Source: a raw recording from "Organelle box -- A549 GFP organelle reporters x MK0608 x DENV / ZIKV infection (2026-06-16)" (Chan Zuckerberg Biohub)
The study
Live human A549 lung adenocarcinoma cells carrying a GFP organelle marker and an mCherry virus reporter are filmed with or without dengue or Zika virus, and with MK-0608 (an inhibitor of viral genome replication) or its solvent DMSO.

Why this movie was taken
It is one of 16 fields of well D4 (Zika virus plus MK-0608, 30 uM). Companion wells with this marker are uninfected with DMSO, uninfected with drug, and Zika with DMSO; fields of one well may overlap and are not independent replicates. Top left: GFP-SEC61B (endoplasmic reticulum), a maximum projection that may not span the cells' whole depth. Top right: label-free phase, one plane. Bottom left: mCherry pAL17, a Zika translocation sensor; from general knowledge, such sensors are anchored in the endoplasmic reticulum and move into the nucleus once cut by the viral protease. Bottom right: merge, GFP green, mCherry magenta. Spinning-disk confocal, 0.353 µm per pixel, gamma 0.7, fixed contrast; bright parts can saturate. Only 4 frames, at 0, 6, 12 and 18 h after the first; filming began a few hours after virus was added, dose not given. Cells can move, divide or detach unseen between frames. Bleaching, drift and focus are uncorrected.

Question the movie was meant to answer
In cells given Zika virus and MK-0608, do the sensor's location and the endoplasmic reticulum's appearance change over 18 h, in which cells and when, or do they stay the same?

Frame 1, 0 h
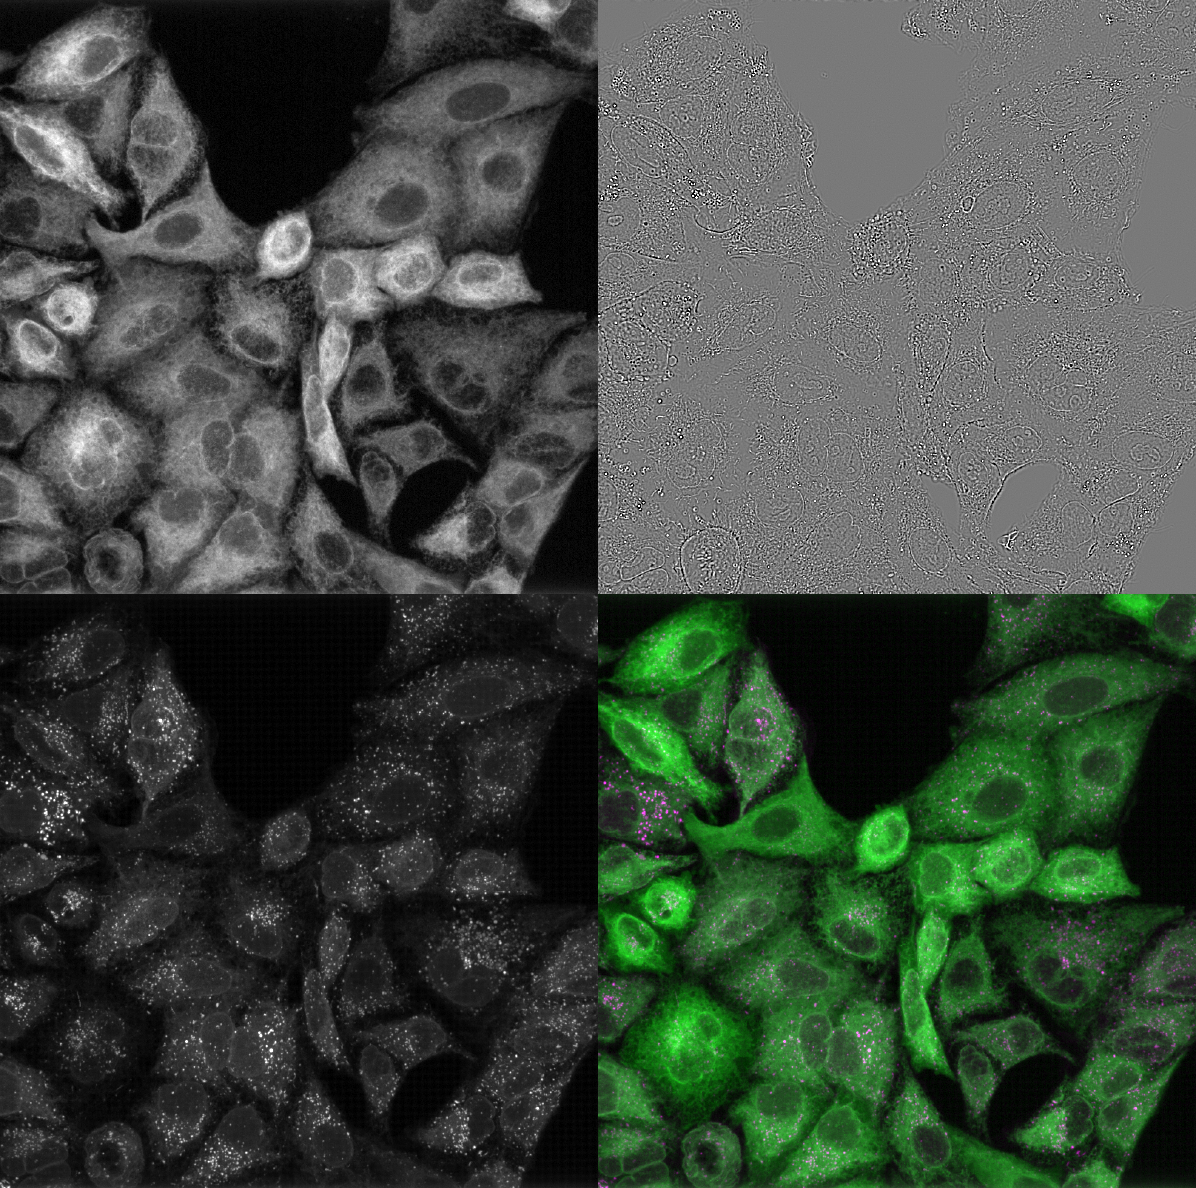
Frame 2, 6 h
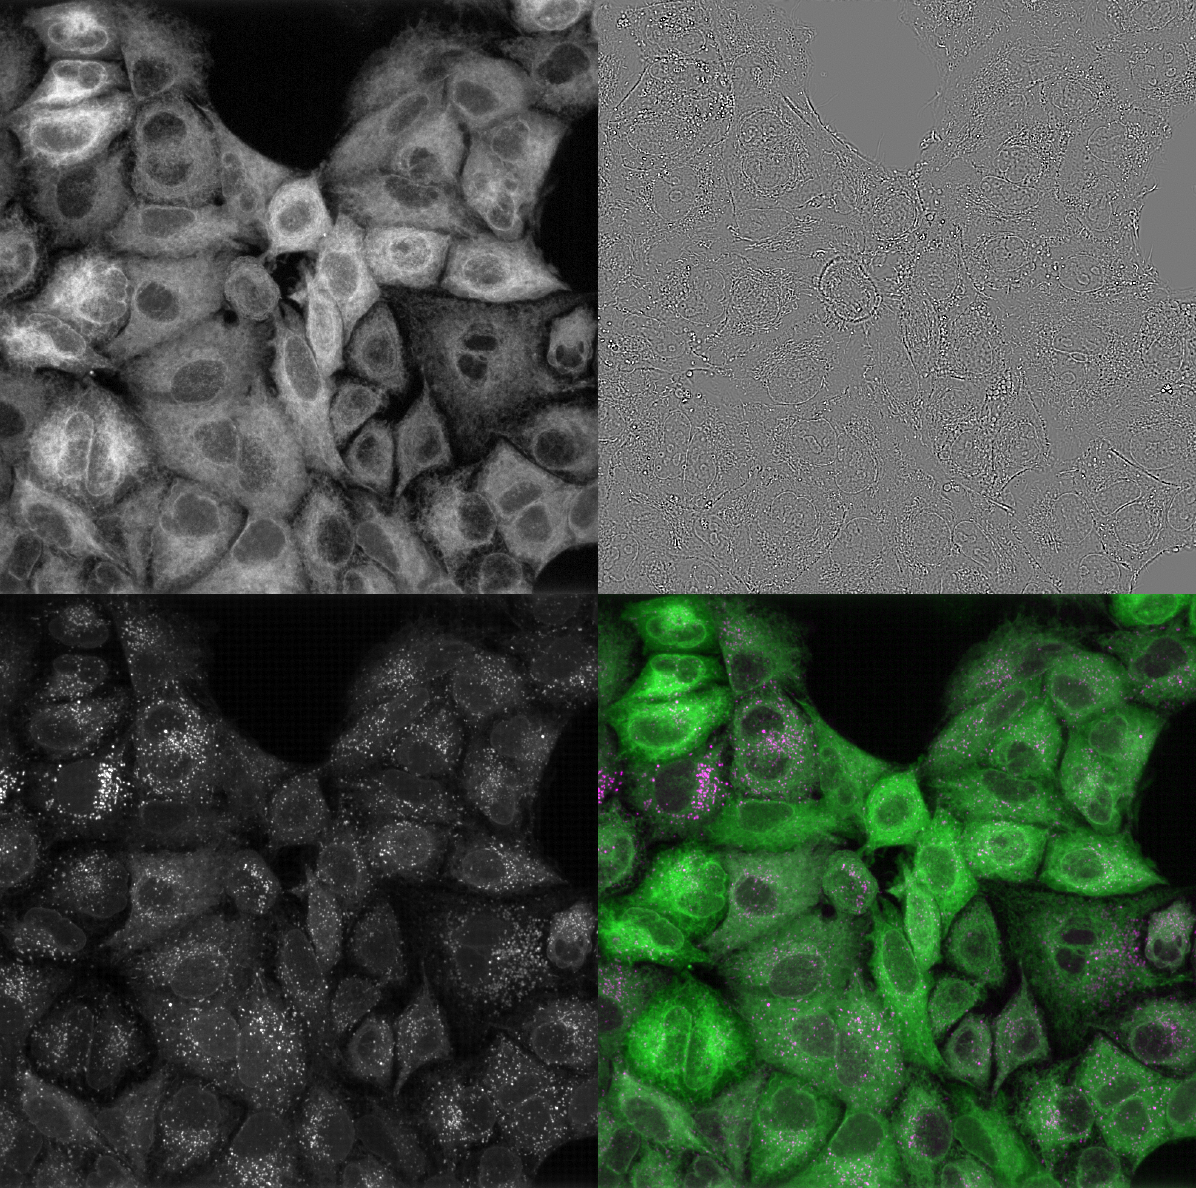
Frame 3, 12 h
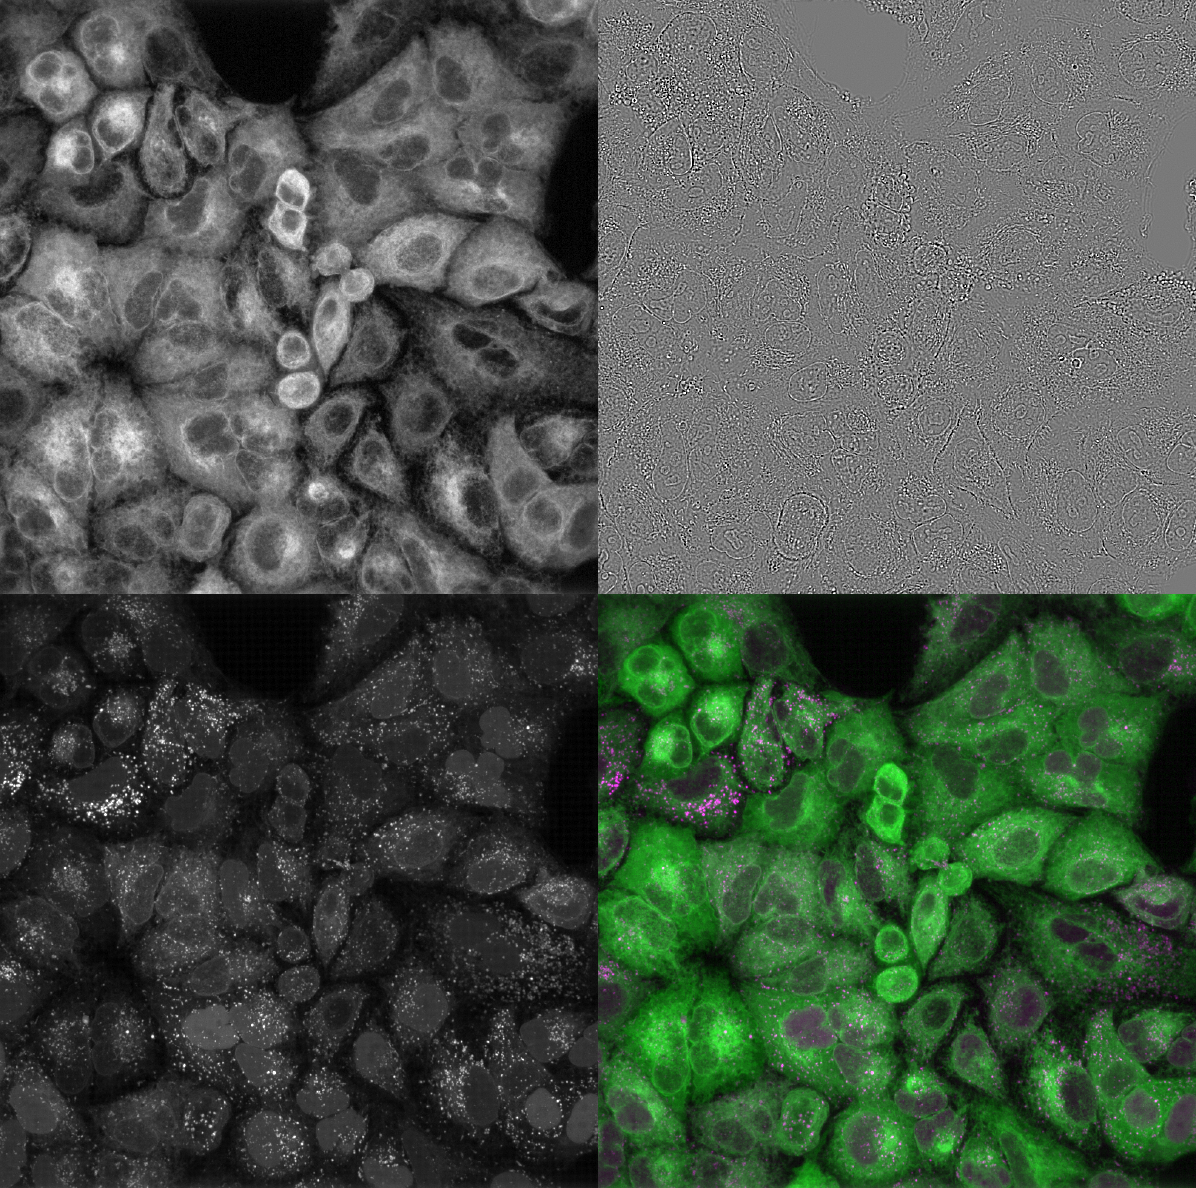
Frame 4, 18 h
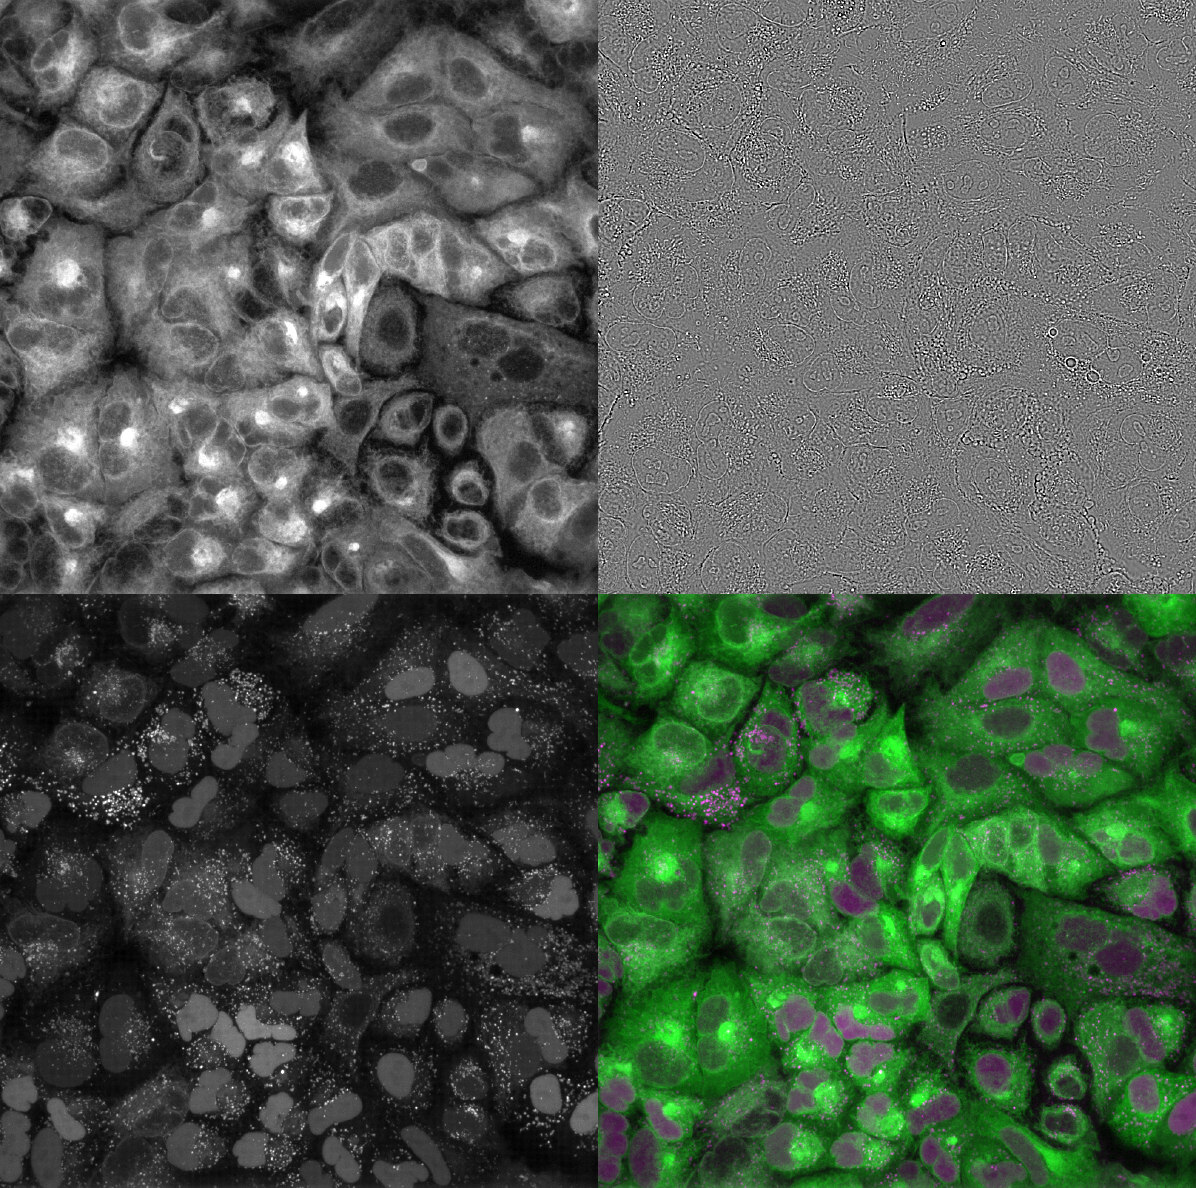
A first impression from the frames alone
Sensor release and ER condensation escape MK-0608 as a late wave rather than being blocked. Seen: nuclei are unfilled at 0 and 6 h, a subset is filled at 12 h, and many more at 18 h, while juxtanuclear SEC61B masses multiply. From the earlier notes, uninfected wells lack filling and the Zika wells without drug are about one frame interval ahead. Established: MK-0608 blocks RNA synthesis, not translation of incoming genomes. Inference: either replication is only slowed in A549, for example through limited conversion of the nucleoside to its triphosphate, or protease from incoming genomes builds up enough to trip the sensor. The two differ in prediction: a non-replicating input should plateau, whereas here the positive fraction is still rising at 18 h.

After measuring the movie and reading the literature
Zika sensor signal comes later under MK-0608
In two fields of one well given Zika virus plus 30 uM MK-0608, a sensor meant to be cut by the viral protease still filled many nuclei by 18 h, and the endoplasmic reticulum still clumped, roughly one 6-hour frame later than in two fields of a Zika well without the drug; the cause of the delay was not tested.

What remains untested comes first: no RNA, dsRNA or NS3 was measured, no protease inhibitor or inactivated virus was used, and each arm is one well. The delay below is a difference between two wells; the drug as its cause, and slowed replication as its mechanism, are inferences.

Seen: in D4_5 the ER-bound sensor leaves nuclei dark at 0 and 6 h, fills some by 12 h and many by 18 h, and compact SEC61B masses multiply beside nuclei. At 18 h, 60 of 311 seeded detections in two Zika+drug fields have a nuclear/ring ratio above 2, against 98 of 305 in two Zika+DMSO fields and 6 of 327 in two uninfected fields; at 12 h the counts are 23/284, 75/302 and 10/315. A mask-based detector agrees at 18 h: 46/74 and 26/45 with drug, 48/53 and 35/39 without. One detector underestimates and the other overestimates, so the counts serve for comparison only.

The 12 h step is weaker. It is visible by eye and by mask in D4_5 (10/46), but the seeded count is 7/150, and D4_7 does not clearly exceed its own baseline. The lag behind the untreated well is 3.9 to 5.9 h at 12 h and 6.3 to 8.0 h at 18 h for pooled fields, and wider for single field pairs, so about one frame. I tested whether the lag lengthens, which would favour slowing over a late start. It does so at one threshold only and not in the D4_5/C4_1 pair, so I withdrew it. Coupling of filling to ER brightness within cells is weak.

I favour incomplete inhibition of replication at 30 uM (about 0.6). Filled nuclei look like untreated ones one frame earlier in brightness, starting cell cover is matched, and published EC50 values reach 20 uM. Late drug addition or a difference in virus dose between wells (0.15 each) remain open. Protease from incoming genomes alone is less likely (0.07), but the first reader's plateau test cannot exclude it, because sensor cleavage probably accumulates. A near-complete antigen block at 11 uM in Vero cells is stronger than what is seen here.

The projection of mCherry is not stated; overlying ER could blur ratios in all arms but does not explain virus-dependent filling. The nearest paper opened, PMC6300258, already reports residual Zika replication under this compound in liver-type cells. What is left as new is a live view of sensor and ER in A549 with a rough delay. More wells, a dose series and dsRNA/NS3 staining would settle it.

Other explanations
1. Drug added late or under-potent in this well (about 0.15). Potency falls when it is added more than about 10 h after infection in Vero cells; the record gives no time of addition. Not excluded.
2. Well-to-well difference in effective virus dose, no drug effect (about 0.15). One well per arm, so not excluded. Starting cell cover is matched, and within drug fields at 18 h crowding goes weakly with more filling, not less (rho 0.26, 0.24), so crowding alone is an unlikely cause. But drug fields end fuller (0.98, 0.95 against 0.89, 0.85).
3. Protease from incoming, non-replicating genomes (about 0.07). For: translation of input need not require RNA synthesis. Against: nuclear brightness like untreated cells one frame earlier, large ER masses. The first reader's plateau test does not decide it, since sensor cleavage is probably cumulative (inference) and constant low protease could also give a rising fraction.
4. Toxicity, leaky nuclei, focus, bleaching, display or resistant virus (together about 0.03). Drug without virus gives 3/162 at 18 h; the rest are unlikely by the uninfected controls or by the short time (inference).

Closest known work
PMC6300258 (opened, passages), nearest: 7DMA, the same compound as MK-0608, at 10, 30 and 90 uM lowers Zika RNA dose-dependently in stem-cell-derived hepatocyte-like cells and Huh7, but the virus "continued to replicate to some extent over time, both in hPSC-HLCs infected with a high and a low inoculum". Same: incomplete inhibition, a dose of 30 uM tested. Differs: other cells, days, bulk RNA. Left as new: only the live view in A549 of sensor and ER, and a rough lag of one frame.
PMC4862633 (opened, passages): EC50 1.3 to 20 uM against Zika in Vero cells; antigen almost completely blocked at 11 uM; potency lost gradually after about 10 h. Differs: fixed cells, stronger block.
PMC12928577 (opened, passages): MK-0608 active against dengue 2 in A549; nucleoside activation differs between cell types. Differs: dengue, end point.
PMC9640912 (opened, passages): ER-anchored sensor enters nuclei from about 8 h in dengue infection, with rising ER signal. Differs: dengue, no polymerase inhibitor in the passages read.
PMC10754076 (opened, passages): Zika gathers ER into perinuclear replication compartments. Differs: no nucleoside analogue in the passages read.
PMC7708840 (not opened; abstract): Zika reorganises central ER.

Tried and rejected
Withdrawn after a check: the claim that the lag lengthens between 12 and 18 h, which depends on threshold and field.
Rejected: the first reader's argument that a rising fraction excludes non-replicating input.
Weak or contrary measurements: 12 h filling in D4_5 is 7/150 by the GFP-seeded count, and D4_7 has a high baseline (6/89, 8/117). Per-nucleus coupling of filling to ER brightness is weak: near zero with the seeded detector; with the mask at 18 h, 42/46 filled and 20/28 unfilled detections have a bright ER patch in D4_5 (p 0.047, one of many tests), 25/26 and 15/19 in D4_7 (p 0.15), and the cut-off is unspecific, as about half of uninfected detections pass it. So I do not claim that filling and ER masses go together cell by cell. The median seeded ratio barely separates the arms (0.93 drug, 0.98 DMSO, 0.78 uninfected at 18 h). Area of bright smooth sensor was dropped because it also rises in uninfected B4_8 (0.091 to 0.136). Ring signal stays higher with drug at 18 h (0.050, 0.045) than without at 12 h (0.038, 0.036), so the stages do not match exactly.
A leftover folder (other2) of unconfirmed identity gave drug-like values and was not counted; the viewer refused it. Cells with an ER mass but a dim nucleus (near x 75, y 440) were not pursued; low sensor expression could explain them.
Projection: GFP is a maximum projection that may miss depth; the record does not say how mCherry was projected. Overlying ER can add signal above nuclei in every arm, but not bright nuclei only with virus. Four frames 6 h apart hide the exact onset and cells were not tracked.

